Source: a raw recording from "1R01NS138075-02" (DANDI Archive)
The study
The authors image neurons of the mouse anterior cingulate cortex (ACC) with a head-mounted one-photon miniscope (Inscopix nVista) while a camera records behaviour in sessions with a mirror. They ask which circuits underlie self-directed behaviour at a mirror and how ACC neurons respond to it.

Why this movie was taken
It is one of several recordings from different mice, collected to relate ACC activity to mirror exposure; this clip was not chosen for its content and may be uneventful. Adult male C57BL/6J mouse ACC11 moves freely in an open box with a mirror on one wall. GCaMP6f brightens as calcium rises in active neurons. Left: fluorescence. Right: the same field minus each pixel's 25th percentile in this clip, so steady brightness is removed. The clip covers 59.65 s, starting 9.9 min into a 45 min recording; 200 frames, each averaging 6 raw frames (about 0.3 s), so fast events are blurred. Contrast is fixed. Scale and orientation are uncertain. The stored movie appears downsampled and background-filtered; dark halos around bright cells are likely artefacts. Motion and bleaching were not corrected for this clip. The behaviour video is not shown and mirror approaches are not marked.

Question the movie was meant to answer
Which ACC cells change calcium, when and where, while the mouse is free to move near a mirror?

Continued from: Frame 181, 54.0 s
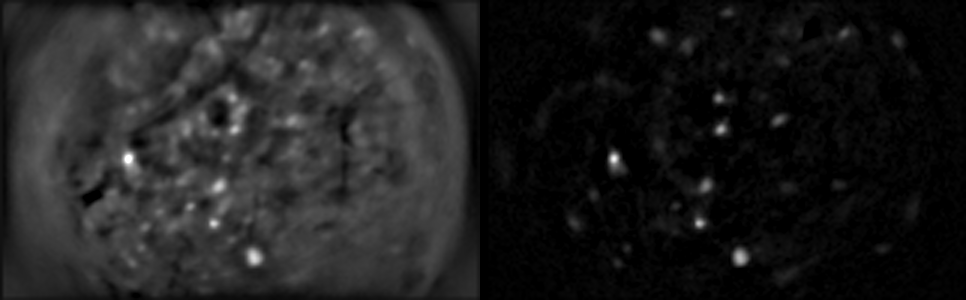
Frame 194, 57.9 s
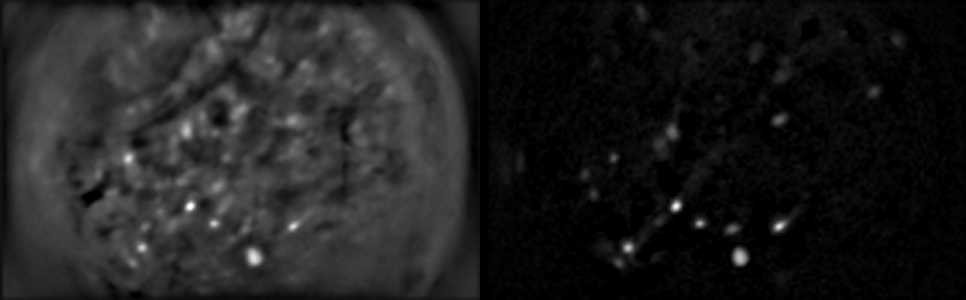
Drive moves from the left-vessel soma and the pair right of the round dark spot to neurons lower in the field. The earlier cells dim over 2-3 s, consistent with slackening firing. The low round neuron peaks around 54.6-55.2 s and then dims unevenly, so this burst is probably followed by continued firing. The small lower-central soma peaks slightly later and decays more.

A broad patch left of centre builds from 54.6 s. As it wanes, a compact soma touching it takes over by 57.9 s, another close handoff. A lower-right cell climbs from about 55 s with a thin process.

By 57.3 s two separated lower-left somata rise together, and both are strong at 57.9 s. The upper is probably the neuron active from 43.8 s, firing again after falling below baseline. A small bead between them lights first, at 57.0 s, followed by a faint line that joins the somata and continues beyond, roughly parallel to the lower-right process. The same beaded line appeared at 44-45 s when these somata were active. These may be similarly oriented dendrites filling with calcium, but a focus change or vessel edge remains possible, and the line does not prove a connection.

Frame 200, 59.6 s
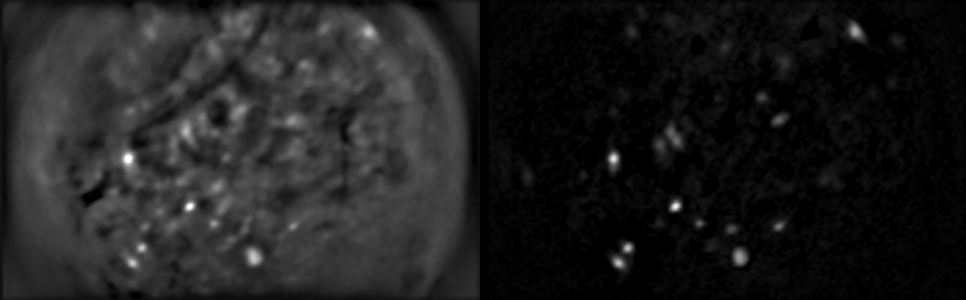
Drive passes to the left-vessel neuron and the farthest-right upper-edge neuron while the lower field winds down unevenly. The left-vessel soma climbs through to 59.6 s and the upper-edge cell from about 58.5 s, so repeated firing is probably adding calcium faster than it is cleared. In the lower-left pair, the upper soma peaks around 58.5 s, then dims as its touching neighbour strengthens and overtakes it, another staggered handoff. The small soma active from 43.8 s stays bright, while the round neuron dims only slowly.

Left of centre, the compact soma fades as the broad patch beside it regains strength by 58.8 s; an elongated signal, perhaps two touching cells, follows by 59.4 s.

The line reaching from the lower-left pair to that small soma is nearly gone by 58.8 s though the somata stay bright, and the lower-right process is gone by 59.4 s. The tissue hardly shifts sideways, so faster dendritic clearance is the more plausible cause, though a slight focus change could do the same. The clip ends with sparse, rotating activity that cannot be tied to the mirror.

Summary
ACC neurons integrate sensory, motor and motivational input. Their firing admits calcium, GCaMP6f brightens, and pumps and exchangers restore baseline. Throughout the minute a sparse, changing subset was active. Early drive passed between single cells and small groups (0-9 s). The low round neuron switched on at 9.6-9.9 s, held raised calcium for over 20 s, lay below baseline by 36-39 s, rose again at 40.8 s to a modest level and surged at 54.0 s. Five separated cells rose nearly together at 28.5 s, whereas most other onsets were staggered. Activity was broadest near 44 s, at about twice the usual number of raised cells, contracted to a trough near 53 s, then rebuilt toward the left vessels and lower left.

Two revisions. The soma brightest near 5 s, the persistent lower-central soma at 28-42 s and the small soma bright from 43.8 s occupy one place, so they are probably one neuron firing in repeated episodes. Each cell's calcium tends to fade at its own repeatable rate (time constants mostly 0.6-3 s), so slow dimming alone does not show firing tapering off. Rises lasting seconds still suggest sustained bursting, but no spikes were recorded.

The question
Partly answered. The movie shows which somata change and where, to about 0.3 s. The low round neuron is below baseline at 0.0 and 39.0 s and bright at 23.4 and 59.6 s. A left-vessel soma is strong at 23.4, 48.0 and 59.6 s. The lower-left pair is active at 0.0, 48.0 and 59.6 s, and the farthest-right upper-edge neuron at 0.0, 39.0 and 59.6 s. Active cells are scattered, with no clear spatial sequence. Sideways motion is far below a soma's width, but averaging, scatter and possible focus changes leave cell counts and fast timing uncertain. The movie cannot show whether any change relates to the mirror, since behaviour is unmarked.

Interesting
1. The low round neuron switches between prolonged activity and quiet. Its dark patch means calcium below its 25th percentile, so it was above that level for most of the clip. This could reflect a lasting behavioural state or intrinsic bursting. The switching is clear, its cause unknown. Compare it with aligned behaviour across all 45 minutes.

2. Close neighbours often exchange activity, as beside the left vessels (7-8, 20-23 and 50-54 s) and in the lower-left pair. Local inhibition or different inputs could explain this. Background filtering dims the surround of a bright cell by only about a tenth of that cell's rise, too little to create these exchanges alone, but chance turn-taking is untested, so my confidence is low. Extract traces from unfiltered data, test against shuffled pairs, then use two-photon imaging while silencing interneurons.

3. Two somata right of the round dark spot rose together near 21, 28.5 and 52.5 s, and may share input. My confidence is low to moderate: the match is unlikely by chance (about 1 in 60), but the pair was picked afterwards. The right upper-edge neuron had a different left companion each time (10-18, 31 and 42 s), so it forms no stable pair, and the five-cell onset at 28.5 s is no larger than shuffled onsets give. Test whether coactivity recurs over the full recording, then image their inputs.

